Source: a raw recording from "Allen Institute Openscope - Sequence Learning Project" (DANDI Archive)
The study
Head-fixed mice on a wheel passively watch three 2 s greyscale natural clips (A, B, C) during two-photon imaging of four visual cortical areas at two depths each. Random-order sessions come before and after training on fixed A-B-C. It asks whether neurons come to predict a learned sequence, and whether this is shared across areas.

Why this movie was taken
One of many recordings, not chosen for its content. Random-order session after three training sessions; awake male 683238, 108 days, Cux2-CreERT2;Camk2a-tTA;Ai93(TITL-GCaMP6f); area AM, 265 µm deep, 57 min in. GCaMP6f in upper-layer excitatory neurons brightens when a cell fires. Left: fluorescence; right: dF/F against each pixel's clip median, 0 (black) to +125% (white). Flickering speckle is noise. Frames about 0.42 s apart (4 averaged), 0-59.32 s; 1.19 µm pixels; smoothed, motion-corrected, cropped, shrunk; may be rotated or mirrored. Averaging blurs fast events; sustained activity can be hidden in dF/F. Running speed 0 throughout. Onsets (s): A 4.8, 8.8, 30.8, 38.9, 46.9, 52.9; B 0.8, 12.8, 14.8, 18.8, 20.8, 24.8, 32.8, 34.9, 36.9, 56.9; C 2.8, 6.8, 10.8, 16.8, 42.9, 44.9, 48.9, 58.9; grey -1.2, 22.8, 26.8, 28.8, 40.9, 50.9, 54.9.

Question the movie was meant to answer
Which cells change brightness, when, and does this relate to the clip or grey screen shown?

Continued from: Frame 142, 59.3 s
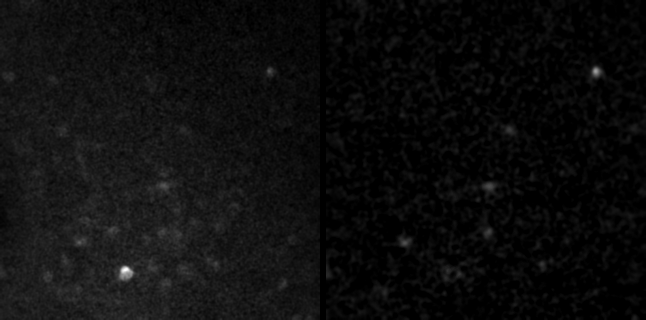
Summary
Excitatory neurons in AM admit calcium when they spike, GCaMP6f reports it, and pumps, exchangers and buffers clear it. Over this minute, with the mouse not running, activity stayed sparse: a few somata were raised at a time, and the active set changed within seconds in clips and in grey. Calcium imaging of this kind mainly detects bursts (PMC8285106), so isolated spikes may be missing. The neuron with the brightest soma burst strongly around 2.5, 15.1, 16.4 and 20.2 to 21.0 s, lighting its dendrites, then cleared its soma over many seconds. It missed four B clips, rose weakly at the end of the next (38.3 to 39.1 s) and fired a smaller burst at 58.5 s. Several distant neurons responded to clip A at fixed lags. The diffuse signal followed the clips but was as large in dim tissue as in bright, and the same clips gave a similar waveform in AM of another mouse, so it is probably mostly stray screen light and not neuropil.

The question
Partly answered, and best for A. The horseshoe-rimmed neuron brightened 1.3 to 1.6 s into all six A clips (6.3, 10.1, 32.4, 40.4, 48.4 and 54.3 s), strongly at first and faintly later. A second fired about 0.9 s into five of six (9.7, 31.6, 40.0, 48.0, 53.9 s; weak at 40.0 s), and a third about 0.5 s into three or four. Shuffling clip labels rarely gave such consistency (p below 0.001 each, among 54 sites tested). Two neurons fired early in the C clips at 6.8 and 10.8 s but not reliably later. The brightest neuron rose late in six of ten B clips, counting the weak 39.1 s event and a 15.1 s burst on a B-to-B boundary, and in no other clip late. But it also rose weakly near 13.0 and 31.6 s, the same shuffle gave p about 0.09, and it was singled out after seeing the data. The candidate C neuron also fired in B (37.0 s) and grey (52.6 s). Grey did not silence AM; one neuron refired at 28.6 s with no screen change. Sequence prediction cannot be judged without the pre-training session.

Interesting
1. The horseshoe-rimmed neuron's A response kept its timing while falling from about 60% to 12% dF/F over six trials, and its resting brightness did not fall. Adaptation or a slow change in state could scale it; confidence is moderate that it shrank, low on why. In V1, responses to natural movies can keep their timing while their size varies across weeks (PMC8397750). Pupil-tracked repeats of A at varied intervals would separate the causes.

2. The brightest neuron's dendrites clear within about a second, its soma over several, and its centre outlasts its rim (4.2 to 5.9, 22.7 to 26.5 s). Fast clearance from thin branches is likely; sensor in the nucleus is a moderate-confidence guess, as GCaMP can accumulate there with long or high expression (PMC9699699). Nuclear staining and a nucleus-excluded sensor would test it. Its slow tail also raises its own median, so dF/F hides its smaller events.

3. The same mid-field and near-edge neurons were active together at 21.5 and 26.5 s, early and late in B. Shared input not locked to the clip is possible, but so is coincidence; confidence is low. Trial-shuffled correlations across the session, including grey, would test it.

